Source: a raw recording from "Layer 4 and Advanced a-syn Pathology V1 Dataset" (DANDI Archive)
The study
Alpha-synuclein preformed fibrils, which seed Lewy-like aggregates, were injected into mouse primary visual cortex (V1), and neuronal calcium was later imaged there in vivo. This Thy1-jRGECO1a mouse, 1226, was imaged 12 months after injection; the file does not say whether it received fibrils or was a control.

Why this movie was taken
It is one of many recordings following V1 activity at an advanced stage; nobody chose it for what it shows. The run is labelled DG, read as drifting gratings; stimulus times are not stored. Two-photon imaging of jRGECO1a, a red calcium indicator in excitatory neurons that brightens when they fire; it does not label aggregates. Left: fluorescence, fixed contrast. Right: same field, dF/F against each pixel's 30th percentile in this clip, black 0% to white +50%; fine speckle is noise, embossed edges are tissue motion. The clip covers 0 to 59.6 s in 150 frames, about 0.4 s apart, each averaging 4 raw frames (10 per second); it is raw frames 127-726 of 1500, so 0 s is not the run's start. Frames were rigidly aligned and smoothed in time and space, which blurs brief events; bleaching was not corrected. Scale not recorded; the view may be rotated or mirrored.

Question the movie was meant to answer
What calcium activity, if any, appears in this V1 field during the visual stimulation run, where and when?

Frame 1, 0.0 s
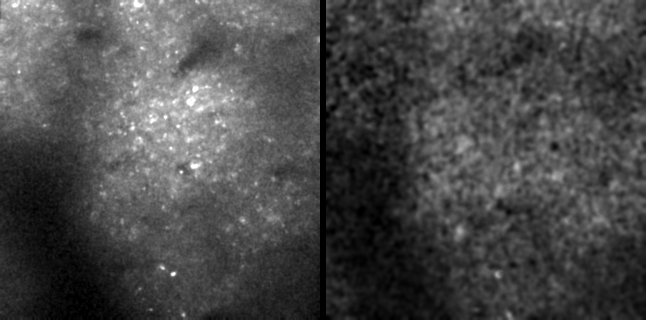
This is a patch of mouse V1 in which Thy1-driven jRGECO1a reports calcium in excitatory neurons. When such a neuron spikes, voltage-gated channels admit calcium into its soma, dendrites and axon, and the indicator brightens, then dims over hundreds of milliseconds as calcium is cleared. In healthy V1, many of these neurons prefer particular grating orientations, so drifting gratings should recruit different subsets in turn. The experiment asks how that activity holds up at an advanced stage after fibril injection, though this mouse's treatment is unknown.

The tissue here is mostly hazy neuropil, the mesh of dendrites and axons, with few clearly outlined somata. Blood vessels probably cast the broad dark shadow along one side and the small dark gaps. Compact bright puncta may be indicator trapped in lysosomes, known for jRGECO1a, or lipofuscin in an aged brain; they cannot be read as synuclein aggregates.

The neuropil sits modestly above its baseline across the well-lit tissue, with a few slightly brighter, roughly cell-sized patches and no strongly active neuron. That could be shared low-level network activity, but uncorrected bleaching would also lift the clip's start, so later frames must decide.

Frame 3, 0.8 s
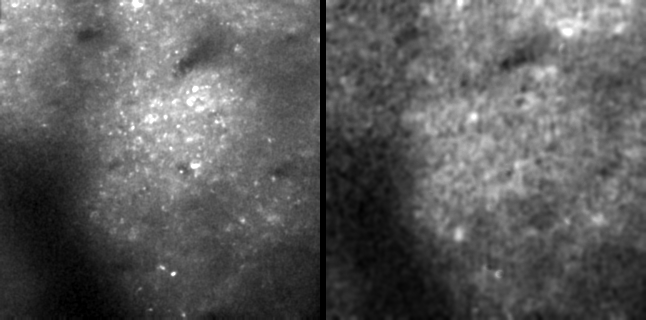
The excitatory network is becoming more active together: jRGECO1a signal climbs over two successive steps across most of the well-lit neuropil while the vessel-shadowed side stays near baseline. Bleaching can only dim the indicator, so this rise counts against it as the sole reason for the elevated start. The neuropil pools calcium from many axons and dendrites, so a broad rise probably means many inputs and local cells firing within the same second, driven by a grating or by a change in arousal; without stimulus times these cannot be separated.

By 0.8 s a compact, roughly soma-sized patch beyond the elongated dark gap, probably a vessel, stands well above its surroundings, with brighter neuropil around it. It is a candidate active neuron. A smaller spot lights up in the central tissue. The tissue moves sideways by only a small fraction of a cell's width here, and the gap looks darker only because the neuropil around it brightens, so displacement is unlikely to explain the broad rise.

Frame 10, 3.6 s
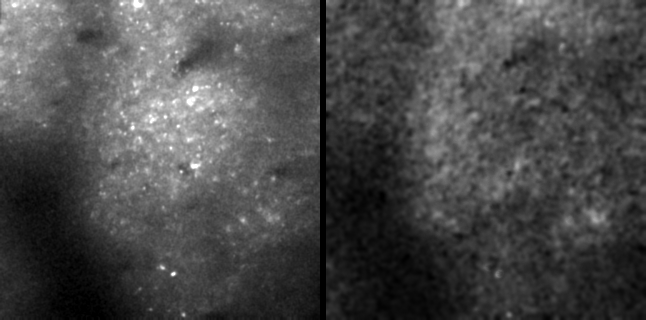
The shared excitatory activity is winding down, while a different set of small sites becomes active in its wake. The broad neuropil signal stays high to about 1.2 s, then sinks in steps to a modest level by 3.6 s, probably as synchronous firing stops and pumps clear calcium from axons and dendrites.

The soma-sized patch beyond the vessel fades from 1.6 s and is gone by 2.4 s, as a firing neuron would. Several compact sites across the tissue farther from that vessel then brighten, peak near 2.8 s and mostly fade by 3.6 s; one cluster on the far flank outlasts them. These may be somata or dendrites of neurons with different tuning, but without stimulus times that is a guess. An elongated body among the central puncta builds from 1.6 to 2.8 s in the same way. It has dark neighbours, but they are much weaker than its own rise and the tissue slides by far less than a cell's width, so it too is probably firing.

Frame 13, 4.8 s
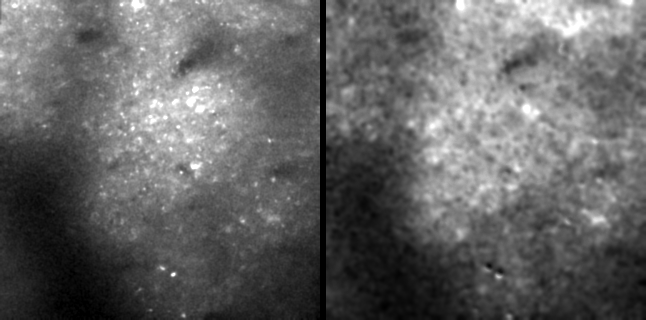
The excitatory network enters a second shared rise, about four seconds after the first. The neuropil barely changes at 4.0 s, then jRGECO1a brightens across the well-lit tissue at 4.4 s and further at 4.8 s, while the vessel-shadowed side stays dim. Bleaching cannot produce this rebound, so many axons and dendrites are probably taking up calcium together again.

The strongest response lies beyond the elongated vessel, in the region that held the earlier candidate neuron. Here it spreads as a broad patch, more like dense local neuropil with perhaps several somata than one cell. The far-flank cluster stays bright throughout, suggesting sustained or repeated firing there.

The tissue's position steps once near 4 s, by less than a tenth of a cell's width, which rearranges the edges of bright puncta but is too small to lift the whole neuropil. One member of the bright pair among the central puncta is already brighter than this step can explain, so a neuron there may be starting to fire.

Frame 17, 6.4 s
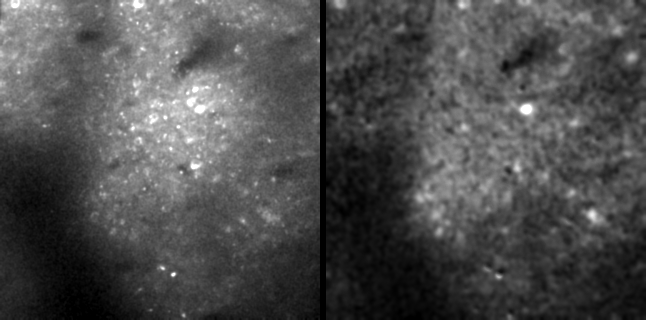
The second shared rise peaks and ends, with individual sites outlasting the network, as they did after the first. The neuropil tops out near 5.2 s and falls most clearly between 5.6 and 6.4 s, staying highest beside the shadowed side. The broad patch beyond the vessel breaks into compact spots by 5.6 s and then fades, supporting several somata or dendrites within it.

Two small sites near other dark gaps peak around 5.6 s and are nearly gone by 6.4 s, probably brief firing followed by calcium clearance. The far-flank cluster persists.

The strongest response is now a compact body among the central puncta, which swells by 5.2 s and shrinks after 5.6 s but stays bright. It has no equal dark partner and the tissue is almost still here, so this is probably a firing neuron.

The elongated gap becomes slightly darker relative to the tissue around it as activity falls. Delayed vessel dilation is possible, but a single small change cannot establish it.

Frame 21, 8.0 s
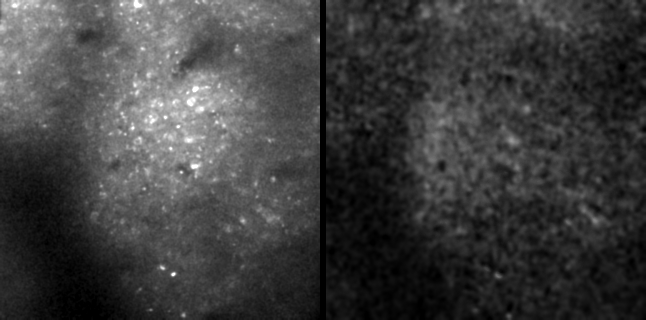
The excitatory network returns to near its quiet level, ending the second shared rise. The neuropil's jRGECO1a signal drops mostly between 6.4 and 7.2 s, then sinks slowly to a weak residue beside the shadowed side, as expected when synchronous firing stops and calcium is pumped out of axons and dendrites.

The compact body among the central puncta shrinks sharply by 6.8 s and is only faint from 7.2 s. That decay suits one neuron's calcium clearing after a burst, and the tissue barely moves while it happens. The far-flank cluster, active for roughly four seconds, also switches off by about 7.2 s; the paired bright and dark streaks left there are motion, not firing.

The elongated vessel's slight extra darkness fades by 8.0 s. A small transient dilation that relaxes would look like this, but so would a minor change in the haze around the vessel. No new strong site appears.

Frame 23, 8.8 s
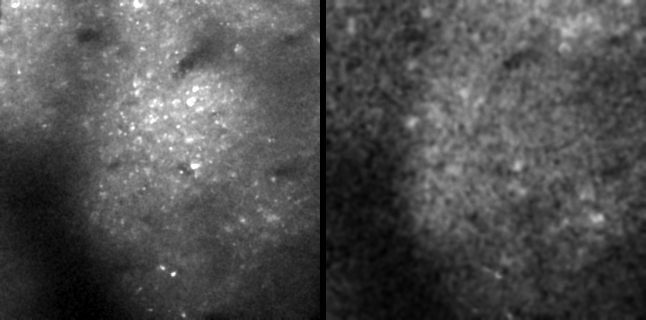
The excitatory network begins a third shared rise: jRGECO1a brightens across the well-lit neuropil at 8.4 s and more strongly by 8.8 s, while the vessel-shadowed side stays dim. Calcium is probably entering many axons and dendrites together again. The previous rises began near 0.4 and 4.4 s, so this roughly four-second spacing favours a repeating stimulus over irregular arousal, though three events without stimulus times cannot prove it.

Some of the same sites respond again. The far-flank cluster brightens by 8.4 s and becomes a compact spot by 8.8 s, losing most of its dark partner, which favours renewed firing. The patch beyond the elongated vessel also returns, beside a small rounded body that is probably a soma.

The tissue only drifts slightly through this rise and the vessel keeps its contrast with its surroundings, so movement is not needed to explain the brightening. A new spot beside a very bright central punctum is still uncertain, because even a small drift can brighten such an edge. The earlier central body does not rejoin.

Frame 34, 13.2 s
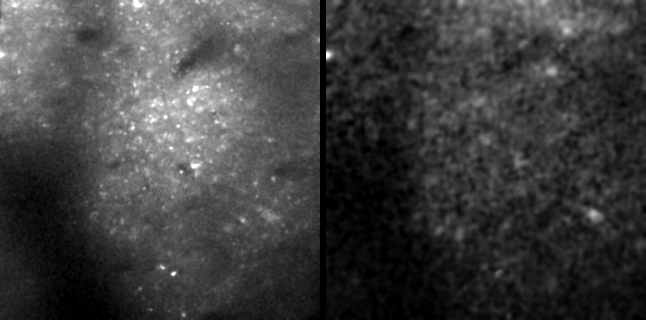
The third shared rise breaks up into local activity and ends by about 11.2 s, and a weaker fourth follows. At 9.6 s the neuropil is brightest beside the vessel shadow, where several compact sites light up, probably somata or dendrites; two remain at 10.4 s and fade by 11.2 s. Near the isolated pair of bright puncta, a body with thin side extensions flares at 9.6 s and is gone by 10.4 s, perhaps a neuron and its proximal dendrites firing briefly.

As the network quiets, a pair of spots beyond the central puncta brightens by 11.2 s. A dark partner makes motion possible, but one spot persists to 12.4 s, favouring some firing.

The neuropil lifts modestly at 12.4 s, on the roughly four-second schedule, but has sunk by 13.2 s. That timing supports a repeating drive, while its weakness suggests recruitment varies. The far-flank cluster, dim since about 11.2 s, is strong again at 13.2 s, supporting repeated firing there, and a new spot appears at the opposite margin.

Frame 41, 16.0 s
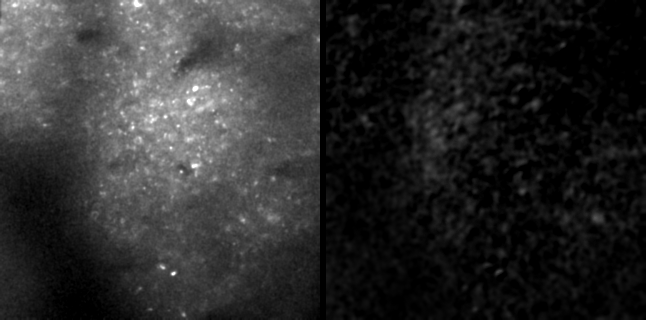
The excitatory network stays moderately active for another two seconds, then falls to its quietest state so far. The neuropil dips near 13.6 s and lifts again to about 14.8 s, only some two seconds after the last small rise, which weakens the case for a strictly four-second drive.

Local sites hand over within it. The spot beyond the elongated vessel fades by 14.0 s as two near the central dark gap strengthen, while the far-flank cluster stays bright to 14.4 s and then weakens. A compact body among the central puncta, faint at 14.4 s, is intense by 15.2 s, dimmer at 15.6 s and nearly gone by 16.0 s. It lies where the elongated body brightened near 2.8 s, so the same neuron has probably burst again and cleared its calcium.

Neuropil beside the vessel shadow fades last. The opposite flank sinks to about its baseline by 16.0 s, no faster than the network fell after its second rise, so an end to shared firing is enough to explain it.

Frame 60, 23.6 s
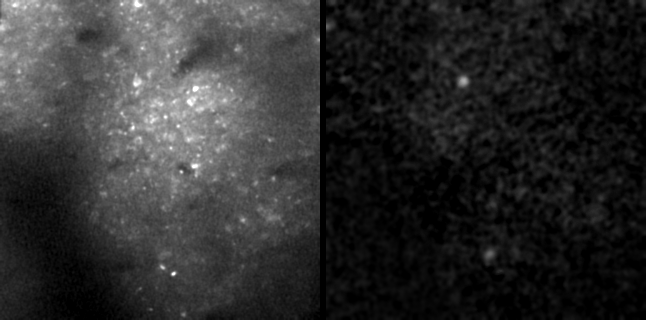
One excitatory neuron now gives the clearest response so far, and gives it twice. A compact soma on the shadowed side of the elongated vessel is active by 18.4 s, reaches the +50% display limit near 19.2 s, weakens at 20.0 s and is indistinct by 21.2 s. At 22.0 s it flares again, more strongly, stays high to 23.2 s and stands out in the raw jRGECO1a image too. By 23.6 s it has dimmed but still glows. With no matching dark partner, this is firing rather than motion, probably two bursts about 3.5 s apart.

The network also rises twice: the neuropil is up from 16.8 to 18.8 s, quiet by 21.2 s, up at 22.4 s and quiet again at 23.6 s. The cell's bursts fall at or just after these peaks, so shared drive probably helps recruit it, though whether by grating or arousal stays open. Other small sites take turns: the far-flank cluster is bright near 17 s, and a compact cell below the central dark gap is active near 20.8 s while the neuropil is quiet. A body beside the isolated bright pair, active at 22.4 s, outlasts the network at 23.6 s.

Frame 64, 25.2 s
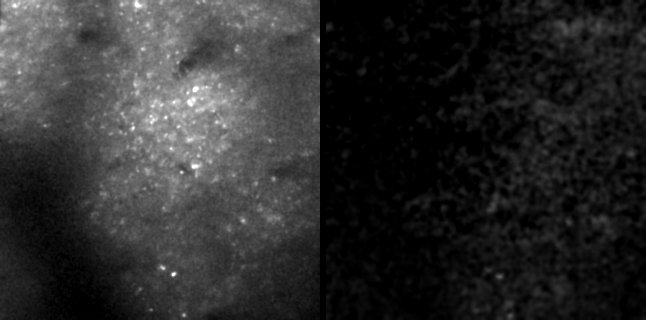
The excitatory network falls to its quietest state so far, then begins a new rise that looks strongest on one flank. The two cells left glowing at 23.6 s, the soma by the elongated vessel and the body beside the isolated bright pair, are both indistinct by 24.0 s. Their firing has probably stopped; jRGECO1a in Thy1 mice halves in under 0.2 s [PMC6181368], so a loss within one step needs no change of depth. The neuropil sinks on through 24.4 s, and by 24.8 s nearly all of it is at or below its baseline.

At 25.2 s jRGECO1a brightens on the flank away from the vessel shadow, most clearly beyond the elongated vessel, where fluorescence has risen by 7 to 9%. Neuropil nearer the shadow has also risen, by 2 to 5%, but from below its baseline, so it still looks dark. Calcium is therefore probably rising across the whole circuit at once, unequally, rather than in one flank alone. No strongly active soma stands out yet.

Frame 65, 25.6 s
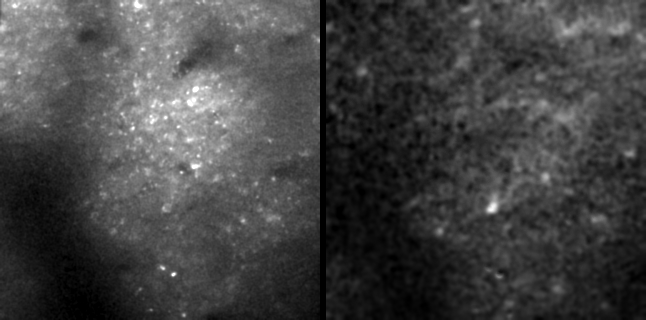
The excitatory network's new rise strengthens and one neuron now stands out within it. jRGECO1a brightens in a single step across nearly all the well-lit neuropil, by about 8 to 14% everywhere, including tissue toward the vessel shadow that still looked dark at 25.2 s. The far flank reaches half its rise only about a tenth of a second earlier, less than the spacing of these frames, so this is better read as one shared response than as activity travelling across the cortex. The band beyond the elongated vessel remains strongest.

The clearest response comes from a compact soma between the central dark gap and the isolated bright pair. It was only a faint streak at 25.2 s, and now it flares and appears as a small ring in the raw fluorescence, as expected when indicator fills cytoplasm around a dimmer nucleus. A short extension toward the central puncta may be its proximal dendrite. With no matching dark partner, this is probably a burst of spikes. Several weaker compact sites brighten too, but the paired edges at the isolated bright puncta are motion.

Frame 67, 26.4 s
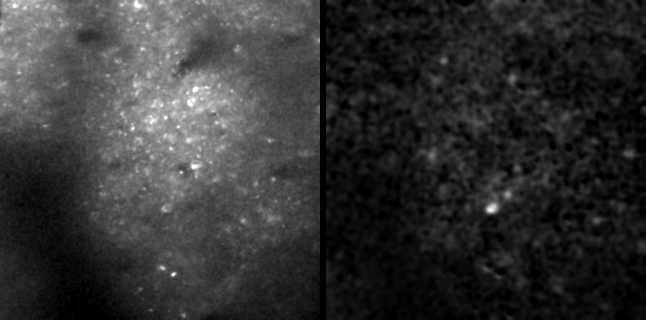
The excitatory network's shared rise ends abruptly, while the neuron that stood out within it stays active. The neuropil's jRGECO1a signal holds through 26.0 s, strengthening a little toward the vessel shadow, then collapses to near baseline across almost the whole field by 26.4 s. Synchronous firing has probably stopped and calcium is being cleared. The indicator is fast enough for this: its half-decay in V1 cells of Thy1 mice is about 0.11 to 0.18 s [PMC6181368], and the bright puncta dim far less than the neuropil over the same step, so a depth shift is not needed.

The soma between the central dark gap and the isolated bright pair is strongest at 26.0 s and only moderately dimmer at 26.4 s. Its larger calcium load, or continued spiking, probably lets it outlast the neuropil. The short extension I called a proximal dendrite now resolves into a separate small spot, so it could be a dendritic segment or a neighbouring cell. The site beyond the dark gap fades with the network, and a weaker one at the far margin lingers.

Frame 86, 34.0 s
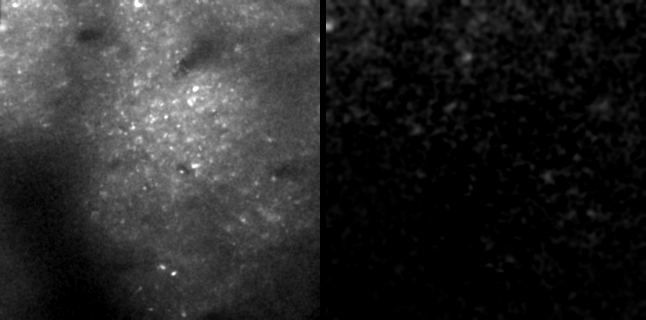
The excitatory network makes two more shared rises, and two neurons burst to the display limit in the first of them. The soma between the central dark gap and the isolated bright pair has cleared its calcium by 27.6 s, while a body on the shadowed side of the elongated vessel, probably the cell active at 22.4 s, flares moderately together with a site on the far flank.

Neuropil then climbs from 28.8 s to a clear peak at 29.6 s. The ring-shaped soma fires again, even more strongly than at 26.0 s and about 3.6 s later, together with a compact body among the central puncta that probably is the one active at 6.4 s. Both are strong from 29.2 to 30.0 s and only weak by 30.4 s, as expected when calcium clears after a burst. The vessel cell is weakly active at 29.6 and 31.6 s.

A second broad rise peaks at 32.8 s. These peaks continue the spacing of roughly 3 to 4 s seen since 22.4 s, which fits a recurring drive without proving it. By 34.0 s the signal is low again, with faint activity around the vessels.

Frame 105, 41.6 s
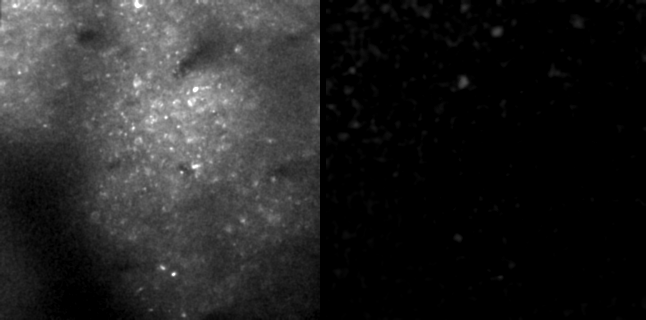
The excitatory network is quiet apart from one strong shared rise, while small groups of neurons fire in turn. After a faint lift near 34.8 s, two compact bodies brighten from 36.8 to 37.2 s and are strong at 37.6 s with little neuropil response. They lie on opposite flanks between the central dark gap and the isolated bright pair. Without matching dark partners, they are probably somata firing sparsely. One of them seems to have been active before, near 21.6 s.

From 38.4 s jRGECO1a brightens across the well-lit neuropil, peaking at 38.8 s, and several soma-sized sites respond, including a strong one on the shadowed side of the central puncta. The earlier pair persists more weakly. Neuropil and cells have nearly all dimmed by 39.6 s and are gone by 40.4 s. At 41.6 s a soma-sized body on the shadowed side of the elongated vessel is weakly active, probably the neuron seen at 22.4 s, with another site near the vessel. A faint spot where a cell fired at 39.2 s suggests repeated firing.

Quiet periods now fall below baseline almost everywhere. The bright puncta, which should not report calcium, have dimmed too, so bleaching is the likely reason rather than a circuit growing quieter.

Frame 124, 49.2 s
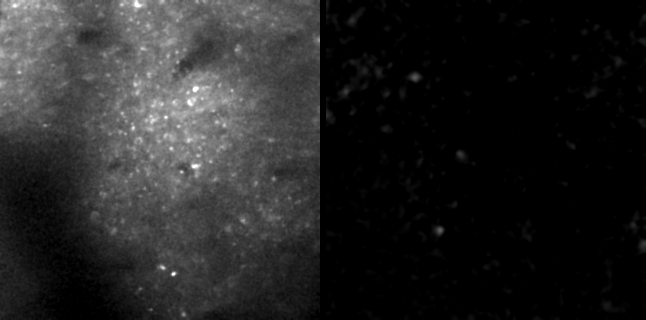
The excitatory network rests, then rises together once, and different neurons dominate its early and late phases. The bodies active at 41.6 s have cleared by 42.8 s, and almost nothing fires through 44.0 s. By 45.2 s three somata flare between the central dark gap and the isolated bright pair, just before the neuropil peaks at 46.0 s. The strongest forms a ring in the raw fluorescence and is the neuron from 25.6 and 29.6 s. The other two are the pair that fired together at 37.6 s, so these two cells probably share some input, and now the ring-shaped soma joins them.

By 46.8 s the ring-shaped soma has gone quiet while its two companions linger weakly. The soma on the shadowed side of the elongated vessel is now strongest, at the same place as at 41.6 s. This handover suggests separately tuned neurons rather than one uniform arousal signal, but the vessel cell's repeats, 4 to 10 s apart since 27.6 s, fit no strict four-second cycle.

The network is quiet again by 48.0 s, except for one site toward the shadowed side that persists at 49.2 s. One member of the pair then weakly reactivates, showing that single cells can respond with little shared activity.

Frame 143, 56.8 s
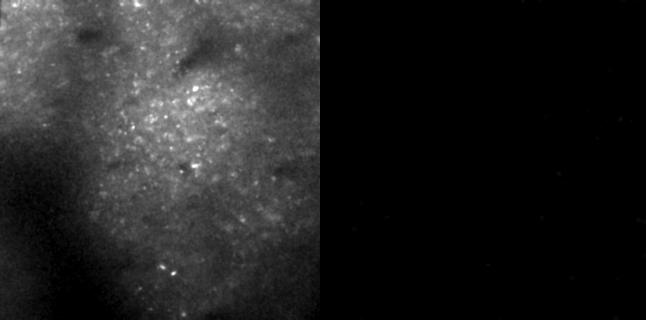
Two excitatory neurons fire strongly together during one shared network rise, and a smaller set follows three seconds later before the circuit rests. By 50.4 s jRGECO1a lifts across the well-lit neuropil by about 11 to 15% from the preceding trough, as much as in the rise at 4.4 to 5.2 s; it looks modest because the baseline has sunk through the clip. Two compact somata flare to the display limit and stand out in the raw fluorescence too. One lies on the shadowed side of the elongated vessel, at the place of the cell seen at 22.4 s, and the other on the shadowed side of the central puncta, at the place of the one active near 39 s. Neither has a matching dark partner, so bursts of spikes are likely. A body beside the isolated bright pair follows at 51.2 s.

By 51.6 s the cell by the vessel keeps only a trace and its partner almost none, as expected when calcium is cleared after a brief burst. A second rise peaks at 53.2 s, somewhat larger on the flank away from the shadow, with moderate activity in the central body that fired at 29.6 s and in small far-flank sites. A faint residue remains at 54.4 s.

Almost no activity is visible at 55.6 and 56.8 s, although the lowered baseline makes this silence look deeper, and brief firing between samples could be missed.

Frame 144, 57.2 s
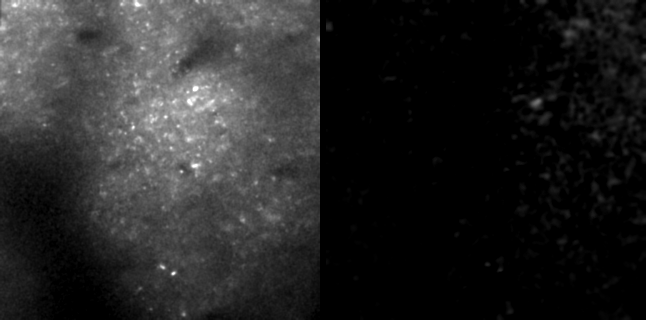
The excitatory network begins to stir again after its silence, most visibly on the flank away from the vessel shadow. jRGECO1a fluorescence there rises in a single step by about 7 to 11%, most densely beyond the elongated vessel. Tissue toward the shadow rises in the same step by about 3 to 6%, but from below its baseline, so it still looks dark. Calcium is therefore probably entering axons and dendrites throughout the circuit together, with a larger response on one side, much as at 25.2 s. This comes about four seconds after the 53.2 s peak, which was also slightly larger on that flank, so recurring drive is plausible.

A compact body beside the central puncta responds most, moderately rather than to the display limit, with a weaker neighbour. It sits where a neuron burst at 15.2 s, so it may be the same cell starting to fire again; the tissue hardly moves here. A fainter soma-sized patch brightens beyond the elongated vessel, where the first candidate neuron lay.

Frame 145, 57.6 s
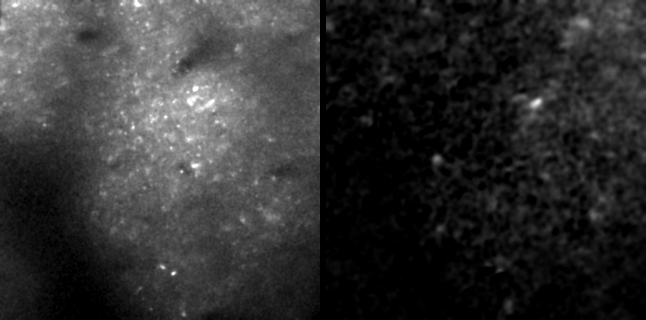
The excitatory network's rise continues across the well-lit tissue. jRGECO1a in the neuropil lifts by a further 4 to 9% everywhere, and now shows above baseline even toward the vessel shadow, though the flank beyond the elongated vessel stays highest. Both sides reach half their rise within about a tenth of a second, too close to order at this frame spacing. This favours one shared input with unequal strength over activity spreading from one flank, although a slight change of depth could still add to the gradient.

The compact body beside the central puncta now stands far above its surroundings and shows as an elongated bright body in the raw fluorescence, with no equal dark partner. A neuron's burst is therefore much likelier than motion, and probably the same neuron that fired at 2.8 and 15.2 s. The weak arc beside it does have a dark edge and is probably displacement. A soma-sized spot on the shadowed side of the central puncta also appears, and the patch beyond the vessel strengthens, probably reflecting further local firing.

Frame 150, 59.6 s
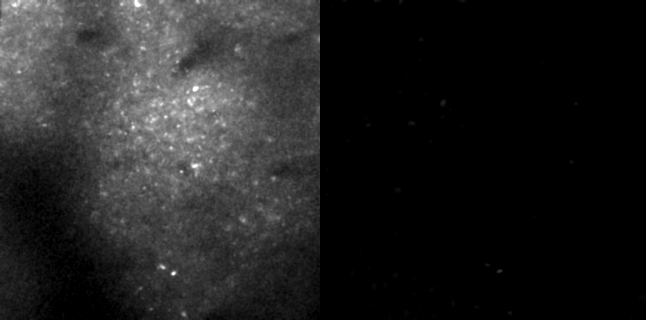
The excitatory network's last shared rise ends, and the circuit is almost silent as the clip closes. The neuropil holds through 58.0 s, then its jRGECO1a signal collapses by 58.4 s and is essentially gone by 58.8 s, probably as synchronous firing stops and calcium is cleared.

Single sites end at different times. The body beside the central puncta dims first, at 58.0 s, and is only a trace by 58.4 s. The soma-sized spot on the shadowed side holds to 58.0 s before fading. A second site farther along that side, where a member of the pair seen at 37.6 and 45.6 s lies, strengthens at 58.0 s and lingers faintly to 58.8 s, suggesting slightly later or longer firing. Two weak spots at 59.2 s are too brief to call.

The fall is no steeper than after earlier rises and the bright puncta do not dim with it, so clearance of calcium explains it without a depth shift. Bleaching has lowered the whole field by now, so the below-baseline signal cannot be read as failing circuit activity or synuclein pathology.

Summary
Excitatory V1 neurons in this field alternate shared activity with sparse firing. Spikes admit calcium, so jRGECO1a brightens in somata and in the neuropil, then dims as calcium is cleared. Shared neuropil rises peak near 0.8, 5.2, 8.8, 18.8, 22.4, 26.0, 29.6, 32.8, 38.8, 46.0, 50.4, 53.2 and 57.6 s, with smaller, less regular ones between. The whole field also dims by about 18%, and bright puncta that should not report calcium dim by about 15%, so bleaching probably explains most of the apparent quietening. Measured from the preceding trough, the rises at 50.4 and 57.6 s are about as large as the one at 5.2 s.

Individual neurons stand out within or between these rises. A soma on the shadowed side of the elongated vessel bursts near 19.2, 22.8, 46.4 and 50.4 s and more weakly at 27.6 and 41.6 s. A ring-shaped soma near the central dark gap fires at 26.0, 29.6 and 45.6 s. Two cells fire together at 37.6 s with little neuropil response, and again with the ring-shaped soma at 45.6 s. One body among the central puncta is active near 2.8, 15.2 and 57.6 s, and another at 5.2 to 6.8 s and probably at 29.6 s. Gratings, arousal or both could drive these rises; sideways tissue motion is far less than a cell's width and does not follow them.

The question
The movie answers this partly. Calcium activity is present: neuropil rises cover most of the well-lit tissue, and compact somata fire around the central puncta, the central dark gap and the elongated vessel. The best evidence is at 22.4, 26.0, 29.6, 45.6 and 50.4 s, when cells brighten in raw fluorescence as well as dF/F, without matching dark partners, and the same cell positions recur. The vessel-shadowed side cannot be judged. Without stimulus times, visual responses and tuning cannot be established, and without the mouse's treatment, nothing here can be attributed to synuclein.

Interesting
1. Shared rises tend to recur about every four seconds. The strongest rhythm in this clip is near 4.0 s, unlikely in matched random traces (about 1 in 100). Two other grating runs, one from this mouse and one from another, also peak near 4 s, though neither is convincing alone; a third does not, and two spontaneous runs peak at 6 s or longer. This fits a repeating stimulus. Confidence is moderate at best, because the timing is irregular and stimulus times are missing. Aligning all 1500 frames to stimulus times would test it.

2. Rises at 25.2 and 57.2 s seem to start on the flank away from the shadow, but both sides rise in the same step and reach half their rise within about 0.1 s. The flank difference is mostly one of size and baseline, so a travelling wave is not supported. Coherent neuropil fluctuation over at least 200 µm is known in mouse V1 [PMC5519560]. Full-rate imaging would settle any shorter delay.

3. A few neurons fire repeatedly in changing combinations: the pair at 37.6 s fires alone and then with the ring-shaped soma at 45.6 s, and the ring-shaped soma fires with a central body at 29.6 s. They could be differently tuned members of overlapping ensembles. Confidence is high for repeated firing and low for tuning. Tracking each soma across repeated, randomised gratings and comparing treated with control mice would test this.

